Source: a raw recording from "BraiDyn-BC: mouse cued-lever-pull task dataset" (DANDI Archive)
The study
25 mice were imaged over 15 sessions while learning to pull a lever with the right forelimb within 1 s of a tone and hold it for water; rest and sensory stimulation under anaesthesia were also recorded. The collection relates cortex-wide activity to movement and learning.

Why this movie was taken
One excerpt of many, not chosen for its content. Awake, head-fixed male VG1-GC#85 (VGluT1-Cre::Ai162, 92 days), training day 1. GCaMP6s in excitatory neurons reports population calcium, not single cells, through intact skull. Left panel: blue-excited fluorescence, fixed contrast. Right panel: blue minus violet dF/F, brighter = more active, -12.0% to +35.7% against each pixel's 25th percentile in this clip; some blood-flow signal may remain on vessels. Olfactory bulbs top, visual cortex bottom, left hemisphere left (may be rotated or mirrored). 199 frames, 0-59.4 s, each averaging 9 raw frames (about 0.3 s), so faster events blur. No scale. Tones (0.2 s, all missed, no water): 3.8, 8.4, 12.9, 18.0, 22.9, 27.9, 32.9, 37.8, 42.8, 47.7, 52.7, 57.7 s. Lever pull: 13.9 s. Licks: 2.9, 8.7-9.0, 13.1-13.4, 23.1-23.4, 25.8, 46.2-46.5, 48.0, 53.1, 57.9 s. Load-sensor movement above session average: mainly 2-4 and 44-60 s.

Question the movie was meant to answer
Does cortical activity change over the minute, where, and is any change related to tones, licking, lever pulling or body movement?

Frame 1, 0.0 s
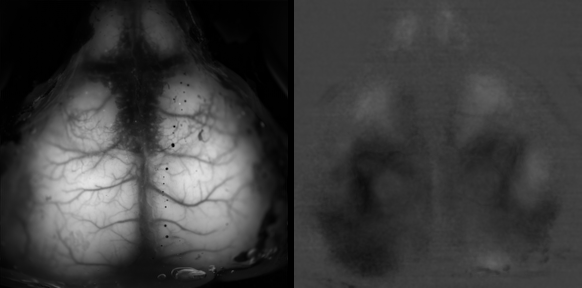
Through the intact skull we are looking at most of the dorsal cortex: frontal and motor areas behind the olfactory bulbs, somatosensory cortex further back and lateral, retrosplenial cortex along the midline and visual cortex at the rear. Excitatory neurons carry GCaMP6s, which brightens when spiking and synaptic input raise their calcium, so each patch sums many cell bodies and much neuropil. Surface vessels absorb light, and violet subtraction removes most, not all, of their blood-volume signal. These areas are linked by callosal, corticocortical and thalamic loops; in other mice, movement and arousal drive much of the cortex together. Here, on day 1, the tone probably means little yet, so the test is whether activity follows tones, licks, the single pull or body movement.

Before any tone or lick, the cortex is fairly quiet but not uniform. Frontal, probably motor, cortex is modestly active on both sides, with weaker signal in the bulbs and a lateral patch, probably somatosensory, in the right hemisphere. Bands around central somatosensory cortex and posterolateral cortex, especially left visual, sit below their low-activity reference. The matched frontal patches suggest shared bilateral drive, perhaps ongoing spontaneous activity or unscored face movement; residual haemodynamics could deepen the dark bands.

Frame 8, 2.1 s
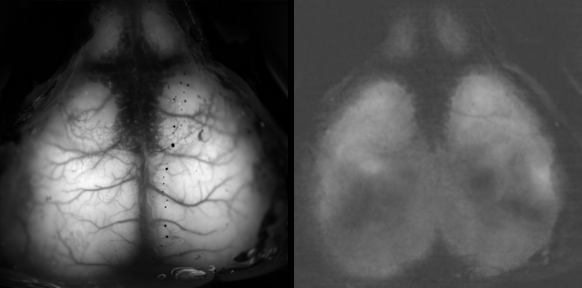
Before any tone or lick, the cortex moves from frontally weighted activity into a broad, bilateral active state. By 0.3-0.6 s, excitatory populations brighten along an arc from frontal motor cortex into anterolateral, probably orofacial and whisker, somatosensory cortex, while visual cortex stays low. Between 0.6 and 1.2 s visual cortex rises too, leaving central somatosensory cortex as a low island, deepest on the right at 1.5 s. By 2.1 s the lateral arc has softened, midline retrosplenial cortex has filled in, and the bulbs are brighter. Small foci stand out in left central (perhaps limb) and right lateral somatosensory cortex.

The first stage fits whisking or facial movement that was not scored; the later spread suggests rising arousal, perhaps through neuromodulatory and thalamic drive. It begins before the main load-sensor movement from about 2 s, so preparation or spontaneous activity is possible, but the foci may be early movement feedback. The fast posterior reversal makes blood flow alone less likely.

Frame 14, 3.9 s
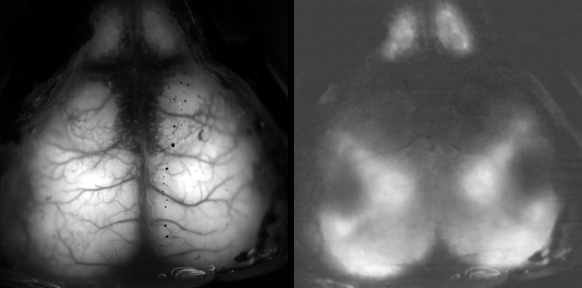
During the load-sensor movement, the cortex shifts from a broad active state to a sharply regional one, moving from front to back. The bulbs and visual cortex rise first, from 2.4 to 2.7 s, before the lick at 2.9 s. The bulbar rise probably reflects faster sniffing, and the visual one arousal- or movement-related gain, as in other mice. From about 3.0 s, medial somatosensory cortex, probably hindlimb and trunk, builds symmetrically through 3.9 s, joined to a band reaching anterolaterally toward forelimb and mouth areas. This fits touch and proprioceptive feedback from whole-body movement, and the band's early left focus supports the feedback reading at 2.1 s.

Frontal motor cortex fades from 3.3 s as this builds, and a lateral, probably whisker, territory stays low. Drive there may be waning, though a lagging blood-volume rise could deepen both. The pattern precedes the 3.8 s tone, so the tone did not cause it; only the last frame could contain any response.

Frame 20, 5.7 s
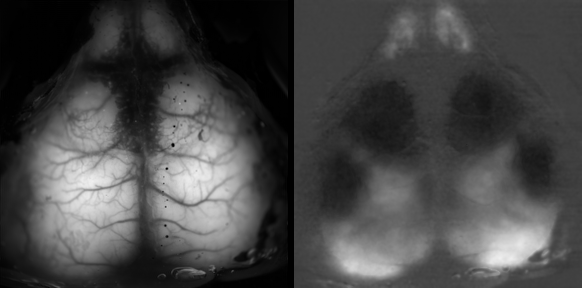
As body movement eases after about 4 s, the cortex loses its movement-related drive unevenly. The load sensor still reads about the session average from 4 to 6 s, several times its resting level, so the animal has not yet gone still. Medial somatosensory cortex, probably hindlimb and trunk, and its anterolateral limb-to-mouth band dim by 4.5 s, partly recover around 4.8-5.1 s, more broadly on the right, then fade by 5.7 s. This fits waning sensory feedback, with slow GCaMP6s decay stretching the tail.

Frontal motor and lateral, probably whisker or face, cortex instead drop below reference on both sides by 4.2-4.5 s. Frontal cortex climbs back toward reference by 4.8 s, the lateral territories only partly, and both sink again by 5.7 s. Such quick, matched reversals suggest shared fluctuations in thalamic or corticocortical drive, and weaken the lagging-blood explanation, though residual haemodynamics could deepen the troughs.

Visual cortex stays active, strengthening again on the right, so posterior drive outlasts the limb signal, perhaps sustained by the remaining movement or arousal. The bulbs weaken late, perhaps as sniffing slows. The first frontal trough follows the 3.8 s tone, but falling activity beforehand and the later repeat make a tone effect uncertain.

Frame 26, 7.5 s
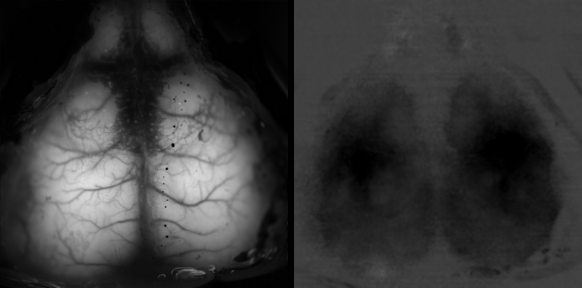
The cortex loses its leftover posterior drive, fires one brief burst, then falls quiet almost everywhere. Visual and medial somatosensory cortex fade from 5.7 to 6.3 s and the bulbs dim too, just as load-sensor movement drops from about average to near rest, so this lingering activity probably ended with the movement, the arousal behind it and the accompanying sniffing.

At 6.6 s frontal motor cortex and the lateral, probably whisker or face, territories jump from below to above reference in both hemispheres, then largely subside by 6.9 s. These regions also sank together at 5.7-6.0 s, which strengthens the case for shared drive through thalamic or corticocortical loops. No tone, lick or pull falls here and body movement is low, so the burst is probably spontaneous or tied to an unscored whisk; its speed argues against blood flow.

By 7.5 s nearly all dorsal cortex lies below reference, deepest in anterolateral, probably forelimb and mouth, somatosensory cortex, especially on the right. Excitatory firing has probably dropped in synchrony, though residual haemodynamics may deepen it. This quiet state precedes the 8.4 s tone.

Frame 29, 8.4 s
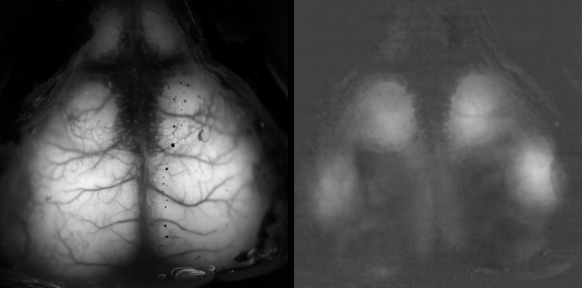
The cortex leaves its quiet state abruptly, but only in the frontal-lateral network. By 7.8 s, frontal motor cortex and the lateral, probably whisker, territories have jumped from below to well above reference in both hemispheres, while central somatosensory and visual cortex recover only partly. This repeats the 6.6 s burst but lasts longer, supporting a recurring network drive, perhaps rebound after synchronised silence or unscored whisking.

The two nodes then separate. Frontal cortex dips at 8.1 s while the right lateral patch holds or strengthens; by 8.4 s frontal cortex partly rebrightens and the right patch becomes the strongest area, clearly outdoing the left. Motor output followed by one-sided whisker or face feedback would fit, but no video confirms it. Midline retrosplenial cortex also rises slightly.

Onset precedes both the 8.4 s tone and the 8.7 s licks. The tone could at most have boosted the last frame, and orofacial preparation remains possible.

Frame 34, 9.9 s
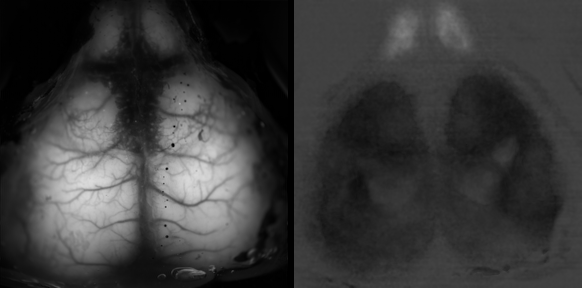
Around the 8.7-9.0 s licks, cortical activity passes from the frontal-lateral network into limb and visual areas, then collapses. At 8.7 s frontal and right lateral cortex are still strong while central somatosensory and visual cortex rise broadly. From 9.0 to 9.3 s those early nodes fade, and medial somatosensory cortex and its anterolateral limb-to-mouth band emerge on both sides, with a sharp right focus, probably forelimb or mouth, and stronger right visual cortex. This resembles the sequence around the 2.9 s lick, but medial somatosensory cortex reaches only about 10% rather than 28%. The load sensor rises to near its average here from almost nothing before and after, so the animal moved its body modestly as it licked; sensory feedback from licking and from posture cannot be separated, and the weaker limb signal fits the smaller movement. The tone could have contributed to the broad rise, but licking overlaps it.

By 9.9 s almost all dorsal cortex is below reference, with only the limb areas relatively spared. So rapid a fall suggests synchronised withdrawal of drive, perhaps deepened by residual blood signal. The bulbs instead brighten through 9.6 s and stay active, probably from continued sniffing, so their input is separable from cortical state.

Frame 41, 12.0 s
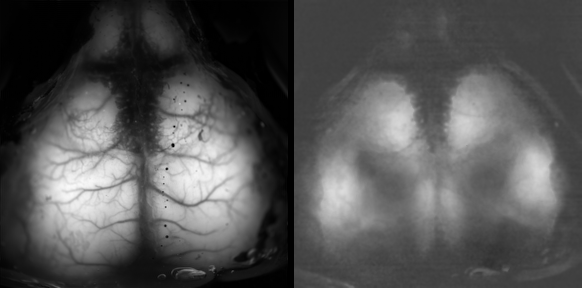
The cortex passes through its deepest silence so far, then the frontal-lateral network fires twice, the second time more strongly and with a midline partner. Quiet peaks at 10.2 s, and the spared limb foci have nearly vanished by 10.5 s, as expected if leftover sensory drive and slow GCaMP6s decay were ending. At 10.8 s frontal motor cortex and both lateral, probably whisker, territories jump together, while central somatosensory and visual cortex stay suppressed. They sag by 11.4 s, then rebuild from 11.7 to 12.0 s.

Only in this second burst does retrosplenial cortex join, as paired strips beside the midline. In other mice it is strongly connected with medial frontal cortex, so frontal activity probably recruits it, or both share thalamic input. No tone, lick, pull or flagged movement falls here, so this recurring network needs no scored event; whisking remains possible.

The bulbs dim by 10.8 s as the network ignites, again separating them from cortical state.

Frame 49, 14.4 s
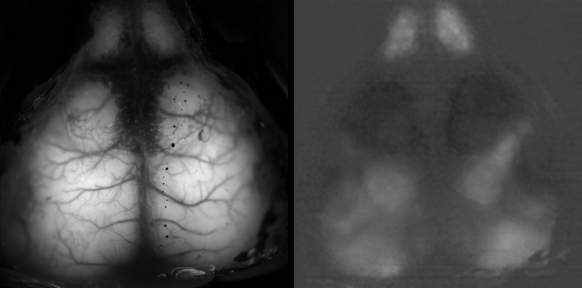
The frontal-lateral burst runs down, then the cortex repeats its front-to-back handover, this time around licking and the only pull. Retrosplenial and lateral activity fades sharply by 12.9 s, while frontal motor cortex stays modestly active. By 13.2 s, just after the 12.9 s tone and during the 13.1-13.4 s licks, most of the cortex rises. By 13.5 s a left central focus, the right limb-to-mouth band and visual cortex emerge as frontal cortex weakens. This is the third such sequence with licking. The load sensor again rises to about average, so feedback may come from mouth, limbs or posture; a tone contribution cannot be separated.

The limb pattern precedes the 13.9 s pull, so the pull did not start it, though preparatory movement or pull feedback may have strengthened it by 14.1 s. The band is sharper on the right, whereas a right-forelimb pull should engage the left hemisphere most. Posture or use of both limbs may explain this: in this mouse on the next day, pulls raised both forelimb zones almost equally.

By 14.4 s frontal cortex is below reference and limb and visual signals are fading, while the bulbs, weak until 13.8 s, have brightened since 14.1 s, probably as sniffing quickens.

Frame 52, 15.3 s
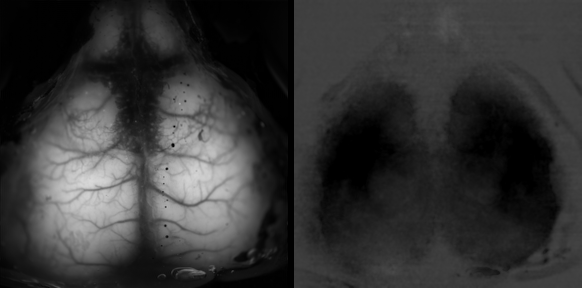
The cortex loses its post-pull activity and drops into another widespread quiet state, the same ending that followed the 8.7-9.0 s licks. Frontal motor cortex leads, already just below reference at 14.4 s; both anterolateral, probably forelimb, mouth and face, somatosensory territories follow by 14.7 s and become the deepest troughs by 15.3 s. The medial limb areas and right visual cortex fade more slowly, surviving as relatively spared islands at 15.0 s before almost vanishing. That lag fits waning sensory feedback and slow GCaMP6s decay, while the matched bilateral fall suggests a shared withdrawal of thalamic or neuromodulatory drive.

The blue-excited signal itself falls in this silence, and the troughs are deepest where recent activity was weak, not in the bright limb and visual areas, so local blood-volume overshoot explains them poorly. A similar silence at 7.5 s had no preceding lick or pull, so it need not be a consequence of the pull. The bulbs stay active until 15.0 s, then fade sharply, probably as sniffing slows.

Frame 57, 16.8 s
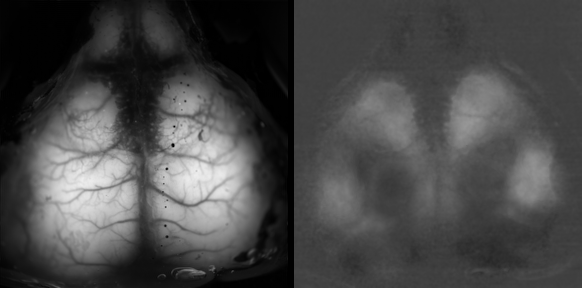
The frontal-lateral network again breaks the silence and fires twice, with retrosplenial cortex joining only the second time, as at 10.8-12.0 s. Recovery starts at 15.6 s with a small right lateral focus and weak frontal activity. By 15.9 s both frontal motor areas and both lateral, probably whisker or face, territories are active, while central somatosensory cortex stays suppressed. The left lateral patch fades first, and the network sags by 16.5 s as small visual foci outlast it.

At 16.8 s it reignites, adding paired midline strips; the right lateral patch is broader and extends further back, so neighbouring populations have probably been recruited.

No tone, lick, pull or flagged movement falls here. The repeated order supports an internally generated cycle, perhaps rebound excitation after synchronised silence that reaches retrosplenial cortex only once excitability has recovered. Two whisking bouts remain possible. The bulbs dim from 15.9 s, again decoupled from this network.

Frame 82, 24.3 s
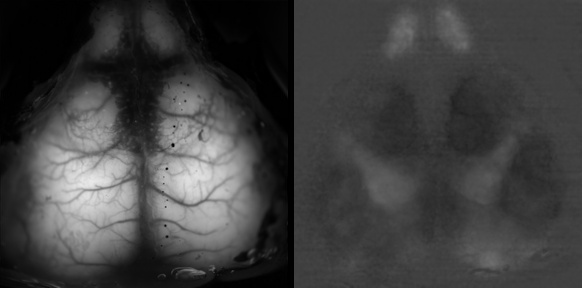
The frontal-lateral network completes its second burst, stays engaged for several seconds instead of collapsing, then gives way to a cortex-wide active state and the familiar lick-related handover. The burst peaks at 17.1-17.4 s, when frontal and both lateral, probably whisker or face, territories reach about 20-25% and retrosplenial and visual cortex join. It weakens by 18.0 s, yet by 19.2 s both lateral territories are intense again while visual cortex is deeply suppressed, suggesting competition between sensory networks or separate thalamic drive. The 18.0 s tone could have contributed, but similar bursts came without one. By 20.4 s activity fills frontal cortex and the anterolateral arc, with faint retrosplenial strips.

By 21.9 s central somatosensory and visual cortex have joined, probably as arousal rises. This precedes the 22.9 s tone and the 23.1-23.4 s licks, so neither started it. At 23.1 s frontal activity has narrowed toward the midline, and the left lateral patch is strongest.

By 24.3 s frontal and lateral cortex are below reference, leaving both limb-to-mouth bands, right visual cortex and the bulbs active. This fourth handover with licking again comes with a rise in load-sensor movement to about average, so it fits combined mouth and body feedback and sniffing.

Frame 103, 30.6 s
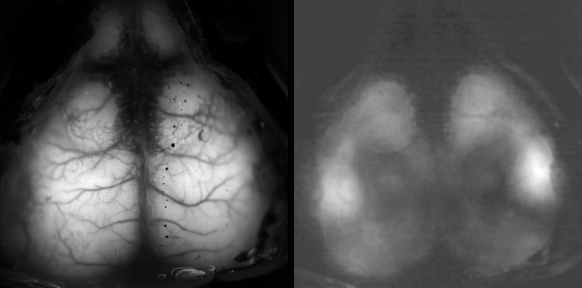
The cortex completes another lick-related handover, falls silent, then rebuilds its frontal-lateral network in two attempts. By 25.2 s frontal motor cortex and the lateral arc have weakly reactivated, more on the right, before the 25.8 s lick. By 26.4 s activity has moved into visual cortex and the limb-to-mouth bands while the bulbs brighten. This fifth such association again fits orofacial preparation followed by sensory feedback and sniffing, with slight body movement on the load sensor.

By 27.6 s, before the 27.9 s tone, both hemispheres are strongly suppressed, deepest in anterolateral somatosensory cortex, and the bulbs have quietened too. Frontal cortex recovers first, faintly at 27.9 s and clearly at 28.2 s, then slips back with the rest of the cortex by 29.1 s. From 29.4 s frontal and lateral cortex recover together while central and visual areas stay low. By 30.6 s both lateral, probably whisker or face, patches are intense, especially the right. The tone may have triggered the brief first attempt, but earlier recoveries from silence needed none. Frontal drive or whisking could recruit the lateral patches. Distinct retrosplenial strips are absent, so a strong burst need not recruit that area.

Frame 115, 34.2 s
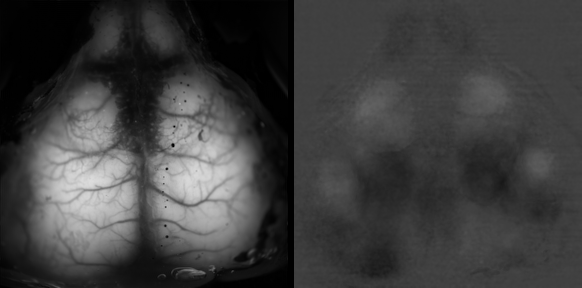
Activity that had been concentrated in the frontal-lateral network spreads backward through the cortex, fades unevenly, and gives way to a weak return of that network. By 31.2 s the lateral, probably whisker or face, activity has extended into visual cortex, most strongly on the left, and retrosplenial cortex has filled in. By 31.8 s the lateral patches are spent and paired troughs occupy anterolateral, probably forelimb or mouth, cortex, while left visual cortex and its front border stay active. Corticocortical spread or staggered thalamic drive could produce this order.

No lick falls here and the load sensor is at rest, so a front-to-back spread requires neither licking nor body movement. The bulbs do not brighten and the limb-to-mouth bands stay weak, so those two features may mark the handovers that do come with movement or licking.

A modest rise, strongest in parietal cortex on both sides, is already present in the 32.7 s frame and so begins mostly before the 32.9 s tone; right visual cortex strengthens by 33.3-33.6 s, but similar shifts occur without tones. By 34.2 s central somatosensory and left visual cortex are suppressed as frontal and lateral patches faintly remain.

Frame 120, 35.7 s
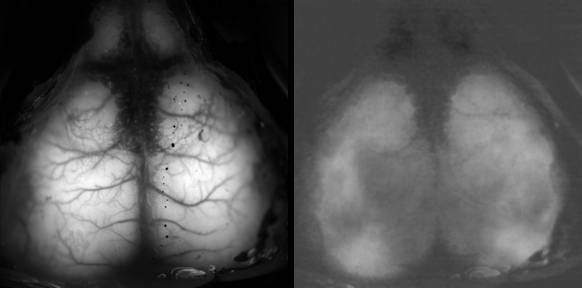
The frontal-lateral network re-engages in steps, then the whole dorsal cortex switches into an active state with no tone, lick, pull or flagged movement. From 34.5 to 35.1 s frontal motor cortex strengthens and joins the lateral, probably whisker, territories through a continuous anterolateral arc in both hemispheres, while central somatosensory and visual cortex stay suppressed apart from a weak left visual rise and a faint right central focus.

The posterior cortex then reverses within about 0.6 s: right visual cortex goes from deeply suppressed at 35.1 s to strongly active by 35.7 s, too fast for blood flow alone. Visual cortex brightens as separate patches with dimmer cortex in front, favouring long-range or thalamic recruitment over a simple wave through neighbouring tissue. Left central somatosensory cortex lags the right.

This repeats the backward spread at 31.2 s, supporting a recurring spontaneous transition, though unscored whisking or arousal could drive it. The bulbs fall below reference meanwhile, so increased sniffing is unlikely to accompany it.

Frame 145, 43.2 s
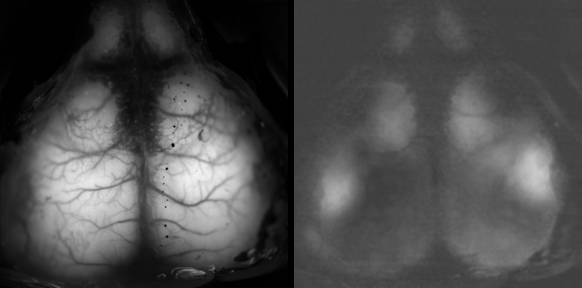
The widespread active state moves into parietal cortex and ends, and activity returns to the frontal-lateral network for several seconds. By 36.9 s bilateral bands in front of visual cortex, dimmer at 35.7 s, have become the strongest foci, so local spread may contribute alongside long-range recruitment. By 37.5 s these have faded. At 37.8 s both lateral, probably whisker or face, territories jump from about 2% to 12-16%, in the same frame as the 37.8 s tone, leaving paired troughs in central, probably limb, somatosensory cortex.

At 39.6 s the frontal-lateral arc is intense while visual cortex is low, resembling 19.2 s. By 40.8 s the left lateral patch dominates at about 36% against 22% on the right, and faint retrosplenial strips appear; after a dip at 42.0 s, the right is slightly stronger by 43.2 s. This switch suggests hemisphere-specific drive, perhaps one-sided whisker feedback, on top of shared excitation.

The 37.8 s tone could have triggered the reignition, though similar jumps came without tones; the 42.8 s tone met a network already rising at 42.6 s. Right medial somatosensory cortex starts to rise from about 42.6 s, and the bulbs brighten only slightly, just before the flagged movement from 44 s.

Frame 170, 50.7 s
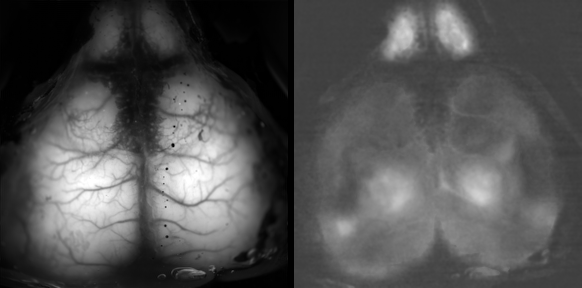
The cortex switches from its frontal-lateral network into a sustained movement-related state as load-sensor movement resumes at about 44 s. Medial somatosensory cortex, probably hindlimb and trunk, begins rising at 43.5-43.8 s, and by 44.4 s it and its limb-to-mouth band are intense on both sides. No lick is near, so body movement alone suffices for this band.

At 45.6 s the medial foci reach about 28-36%, while frontal, especially anterolateral, and lateral, probably whisker or face, cortex fall below reference. In other mice, running likewise lowers whisker-cortex membrane potential and raises limb motor cortex (PMC5883328). Band and frontal rim re-expand at 46.8 s, after the 46.2-46.5 s licks, collapse by 47.7 s, then return at 48.3 s, just after the 47.7 s tone and 48.0 s lick, and again at 49.2 s. Blue-excited fluorescence falls less in these dips than in earlier silences, so the violet subtraction supplies much of their depth.

The medial foci outlast earlier episodes but wane to about 15% by 50.1 s, while load-sensor movement is larger still, so they do not simply track its size; adaptation or posture is possible. Posterolateral foci, perhaps auditory, higher visual or caudal whisker cortex, persist across the tone. The bulbs dip at 48.6 s, then strengthen to about 25%, probably with sniffing.

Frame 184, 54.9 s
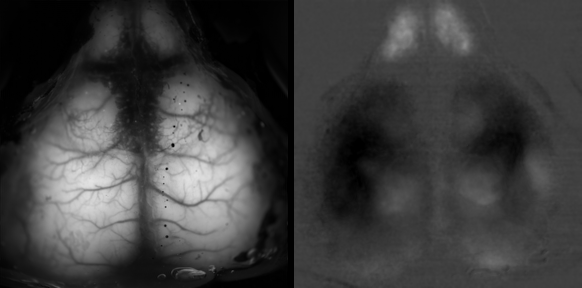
Renewed body drive probably pushes the cortex into its strongest posterior-versus-anterior split. By 51.3 s medial somatosensory cortex, probably hindlimb and trunk, re-intensifies on both sides, so its dimming around 50 s was more likely a pause or posture change than lasting adaptation. By 52.2 s visual cortex is intense too, above 30%, perhaps from movement-related gain, while frontal and anterolateral cortex sink below reference, as at 45.6 s. This again suggests competition or diverted thalamic drive, but the frontal depth rests largely on the violet subtraction: blue-excited fluorescence there stays above its level in the earlier silences, so a true cessation of firing is less certain.

By 53.1 s the frontal-lateral arc has jumped back above reference, after the 52.7 s tone and in the frame of the 53.1 s lick. Orofacial activity fits, but tone and rebound remain possible. The arc has gone by 53.7 s; by 54.3 s a small left focus, perhaps forelimb, stands out.

By 54.9 s most cortex is suppressed except weak medial, right lateral and right visual foci, although the load sensor stays above average, so movement alone does not hold the active state. The bulbs dip at 52.8 s, then partly recover.

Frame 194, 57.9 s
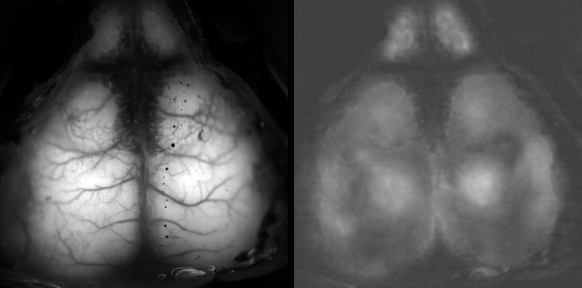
The cortex drops to a deeper trough, then recovers twice, while medial somatosensory cortex, probably hindlimb and trunk, keeps its own drive. By 55.5 s frontal and anterolateral cortex are strongly suppressed, especially the left anterolateral territory, while the medial foci hold near reference. Most of the deficit is gone by 55.8 s, too fast for blood flow alone.

By 56.4 s those medial foci are strong, the left one reaching anterolaterally toward forelimb cortex, and visual cortex rises modestly, fitting renewed body feedback during the flagged movement. No tone or lick is near. Frontal and lateral cortex sink again by 57.0-57.3 s as the medial foci fade more slowly.

At 57.6 s frontal and lateral, probably whisker or face, cortex jump to about 10-18%, and by 57.9 s they are active alongside strengthening medial foci, so the competition suggested at 45.6 and 52.2 s is not obligatory. The jump shares a frame with the 57.7 s tone and precedes the 57.9 s lick, so tone, rebound or orofacial preparation could produce it, but not lick feedback. A bright midline line follows a vessel, so it is weak evidence for retrosplenial firing. The bulbs strengthen from 56.4 s through the frontal dip, again separate from the frontal-lateral network.

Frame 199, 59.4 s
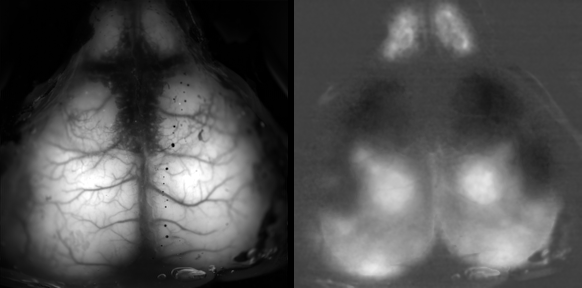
The cortex makes one more front-to-back handover, ending in the split between body-visual and frontal-lateral activity seen at 52.2 s. After the 57.9 s lick, medial somatosensory cortex strengthens on both sides and regains its anterolateral extensions toward forelimb cortex by 58.2 s, fitting renewed limb and trunk feedback as load-sensor movement reaches its largest value of the clip. Frontal and lateral, probably whisker or face, cortex fade by 58.5 s and sink below reference, deepest in right frontal cortex, by 59.4 s. Visual cortex climbs steadily meanwhile, perhaps through arousal or movement-related gain.

Posterolateral foci, stronger on the left at first, precede this visual rise and then merge with it. They follow the 57.7 s tone, so auditory input is possible, but similar foci appeared at 56.4-56.7 s without a tone. The bulbs stay strong, probably with sniffing.

Over the minute, activity clearly changes: bulb and medial limb signals follow body movement best, though the limb signal is no stronger here than in smaller movements at 45-47 s. Handovers often accompany licking, which before 44 s always came with some body movement; one pull is too few to judge, and no consistent tone response stands out.

